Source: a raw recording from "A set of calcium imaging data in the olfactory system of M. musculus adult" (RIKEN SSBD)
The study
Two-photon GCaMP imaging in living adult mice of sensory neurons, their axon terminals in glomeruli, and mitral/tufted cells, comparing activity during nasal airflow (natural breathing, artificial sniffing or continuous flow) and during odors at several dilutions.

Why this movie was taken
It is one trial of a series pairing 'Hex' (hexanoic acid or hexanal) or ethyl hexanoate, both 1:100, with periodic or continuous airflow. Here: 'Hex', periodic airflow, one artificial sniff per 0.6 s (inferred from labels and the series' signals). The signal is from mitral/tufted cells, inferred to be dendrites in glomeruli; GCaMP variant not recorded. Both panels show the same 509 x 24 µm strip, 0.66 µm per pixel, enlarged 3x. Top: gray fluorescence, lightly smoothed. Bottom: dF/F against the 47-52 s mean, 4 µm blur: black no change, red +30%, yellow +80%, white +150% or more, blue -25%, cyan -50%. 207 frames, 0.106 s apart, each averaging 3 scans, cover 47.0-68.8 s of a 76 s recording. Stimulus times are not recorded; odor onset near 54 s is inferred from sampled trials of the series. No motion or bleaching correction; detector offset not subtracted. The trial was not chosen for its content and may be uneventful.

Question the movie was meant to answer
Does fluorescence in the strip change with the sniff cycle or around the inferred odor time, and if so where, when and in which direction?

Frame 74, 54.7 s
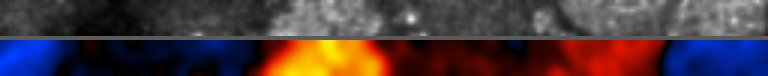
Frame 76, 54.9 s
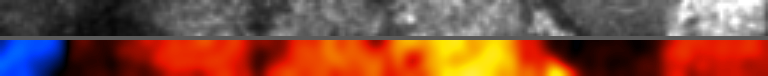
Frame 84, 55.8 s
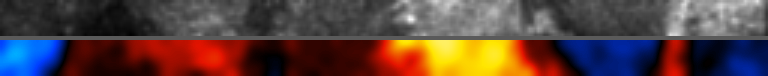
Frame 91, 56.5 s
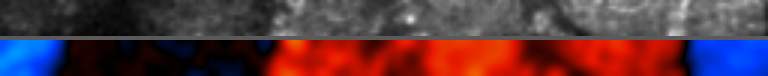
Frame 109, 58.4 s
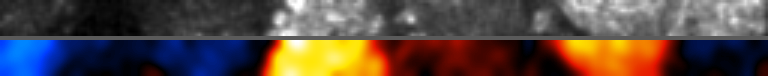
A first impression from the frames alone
Odor nearly abolishes both the calcium level and the sniff rhythm of one airflow-driven glomerulus. Frames: before odor this tuft swings about 30% trough to peak on every sniff. From 54.7-54.9 s it misses its usual rise, then sits about 25-36% low with only about 5% swing until about 61.3 s, while the bright end keeps its rhythm. The thin bright process inside it fades and reappears at 61.9-62.0 s, though fixed landmarks elsewhere stay in focus. The loss starts within one sniff of the first odor surge. Inference: a near-tonic block of an airflow response, by interglomerular inhibition, presynaptic inhibition of sensory terminals, or odor suppression of the sensory neurons. Established: suppressed mitral/tufted responses are known, so the novelty lies in near-complete loss of sniff coupling rather than a sniff-by-sniff dip.

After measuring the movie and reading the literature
An odor nearly silences one airflow-driven glomerulus
In one mouse, one spot in the olfactory bulb that lights up with every artificial sniff of plain air went almost quiet, in both average level and sniff rhythm, while one particular odor was present, in both trials of that odor that were opened.

The cause of this silencing cannot be tested here: there is no sensory-terminal, glutamate or drug experiment, no red marker and no no-odor trial. One account that I could test, a single shared gain on level and rhythm, came out against: the resting fluorescence it needs differs between Hex (about 20.8), ethyl hexanoate (10.7) and recovery.

What is seen is solid. Airflow alone drives the far-left glomerular domain, whose fluorescence swings by about 59% of its mean on each 0.6 s sniff. When Hex arrives near 54.7 s, the domain misses the sniff on which others first respond, decays over about half a second and stays low until about 61 s. Mean falls 58% and absolute swing 86%; the repeat gives 58% and 87%. Near-abolition of rhythm thus occurs in 2 of 2 Hex periodic movies. Ethyl hexanoate with periodic flow only halves the swing (1 of 1). The mean falls in 6 of 6 movies, including three with continuous airflow, where no sniff rhythm exists and the level does not rebound between odor pulses. All are the same strip, so this is one glomerulus, apparently in one animal.

It is not produced by the display or processing. Averaging removes 5% of the swing in every period alike, all four sub-regions of the domain agree, the border is sharp, landmarks hold in the Hex trials, and the signal returns. An axial shift limited to this end is unlikely but not formally excluded without a marker.

It is selective during odor: of five rhythmic domains in the main movie, only this one is nearly silenced; D5's swing nearly triples. It is not unique, however: D2, first excited by Hex, loses its rhythm almost entirely after the odor in both Hex periodic trials.

The best guess, about 45%, is reduced input, perhaps odorant inhibition of the sensory neurons. Onset within a frame of the first excitation, spared neighbors and odor-specific strength favor it. The one-frame lag, D2's post-odor silence and the narrow field leave lateral inhibition (about 35%) and presynaptic inhibition (about 13%) open.

The nearest paper opened, PMC8059884, already reports odor-suppressed mitral/tufted glomeruli, usually with less glutamate, and PMC13116878 describes airflow-dependent basal activity that allows decreases. What remains is the measured near-loss of an airflow-locked rhythm in one domain. The probable source, Iwata et al. 2017, could not be opened; its Figure 8 or S8 may plot these traces. This is a clear, repeatable example of a known kind of response, best followed up in matched sensory-terminal recordings.

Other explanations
1. Interglomerular inhibition of mitral/tufted tufts, about 35%. For: several domains are excited one frame earlier; PMC11908152 models and sees suppressed glomeruli. Against: D5 and the bright end escape; ethyl hexanoate drives D4 harder (34 to 144, against 43 to 68 for Hex) but suppresses less. Strong drivers outside the strip are unseen.

2. Presynaptic GABA-B/dopamine inhibition of sensory terminals, about 13%. For: seconds-long recovery. Against: PMC7335155 states that GABA-B reduction is largely intraglomerular, and no excitation is seen here first. Not excluded.

3. Depolarization block or hidden excitation, about 3%: no initial rise in 6 of 6 movies at 0.106 s resolution.

4. Focus shift, motion or bleaching, about 1-2%: sharp boundary, stable landmarks in Hex trials, recovery, repeat. No red marker to settle it fully.

5. Loss of airflow, about 1%: the bright end keeps its swing (80.0 to 69.6) and D5's grows.

6. The residual rhythm is out-of-focus light from neighbors: open; would make silencing more complete.

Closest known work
Nearest: PMC8059884 (Moran et al. 2021, opened). Same: odor-evoked suppression of mitral/tufted glomerular calcium, often with reduced glutamate; 1.8% of glomerulus-odor pairs in anesthetized and 21% in awake mice. Differs: passages read do not quantify loss of an airflow-locked rhythm. What is left as new: only the size of that loss (-86%, -87%) in one domain for one odor.

PMC13116878 (2026, opened): airflow-dependent basal activity permits graded decreases ('Inhibited-glomeruli'). Differs: slow ratiometric level, no sniff-by-sniff swing.

PMC6597857 (Short & Wachowiak 2019, opened): inhalation-linked suppression rare at 0.25 Hz; cites reports that about a third of mitral/tufted cells are suppressed. Differs: per-inhalation dips in cells.

PMC7335155 (Zak et al. 2020, opened): odor antagonism and some inhibitory responses in sensory neurons. Differs: input side, odor mixtures.

PMC7378796 (2020, opened): sniff-locking without odor. Differs: no comparable block in passages read.

PMC11908152 (2025 preprint, opened): suppressed mitral/tufted glomeruli, modelled with interglomerular inhibition. Supports rival 1.

Inagaki et al. 2020: title seen; not read.

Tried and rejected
Single-gain account of level and rhythm: tested, not supported by a consistent F0. The earlier check in a check used F0=22 (its printed label says 24) and ran 1.4-1.6 in the 60.2-61.4 s transition and 1.47 in ethyl hexanoate, also against it.

Loss of rhythm as clearly separate from loss of level: also not shown. After darkest-tissue subtraction the fractional swing falls from about 63% to 23% in Hex, but in ethyl hexanoate it changes little (60% to 49%, before subtraction), and the true resting level is unknown.

Measurements against a clean story: D2 loses its rhythm after Hex (0.2 and 1.0 left); the residual rhythm is real and 40-55 ms earlier in Hex trials; bright end and edge swings also shrink modestly (-13%, -20%; edge -39% in Hex_7); spot contrast falls 5-7% in odor in Hex trials; in ethyl hexanoate trials landmark registration shows 1-2 px apparent shifts beside brightening tissue, so stability is firm only for Hex.

Raw-data handling: averaging three scans cuts a 1.667 Hz swing by only 5%, equally before and during odor, so it cannot produce the loss. The excerpt (47-68.8 s of 76 s) includes baseline and recovery. Gamma and black-level clipping could alter percentages, but means stay well above the darkest tissue (24-27 vs about 4). A single optical plane and narrow strip leave axial shifts and outside drivers unseen. Onset order is limited by 0.106 s frames; continuous-trial onset by noise. The Hex_4 exponential fit is not meaningful. A check failed and was rerun as 24; a check opened an unrelated paper.

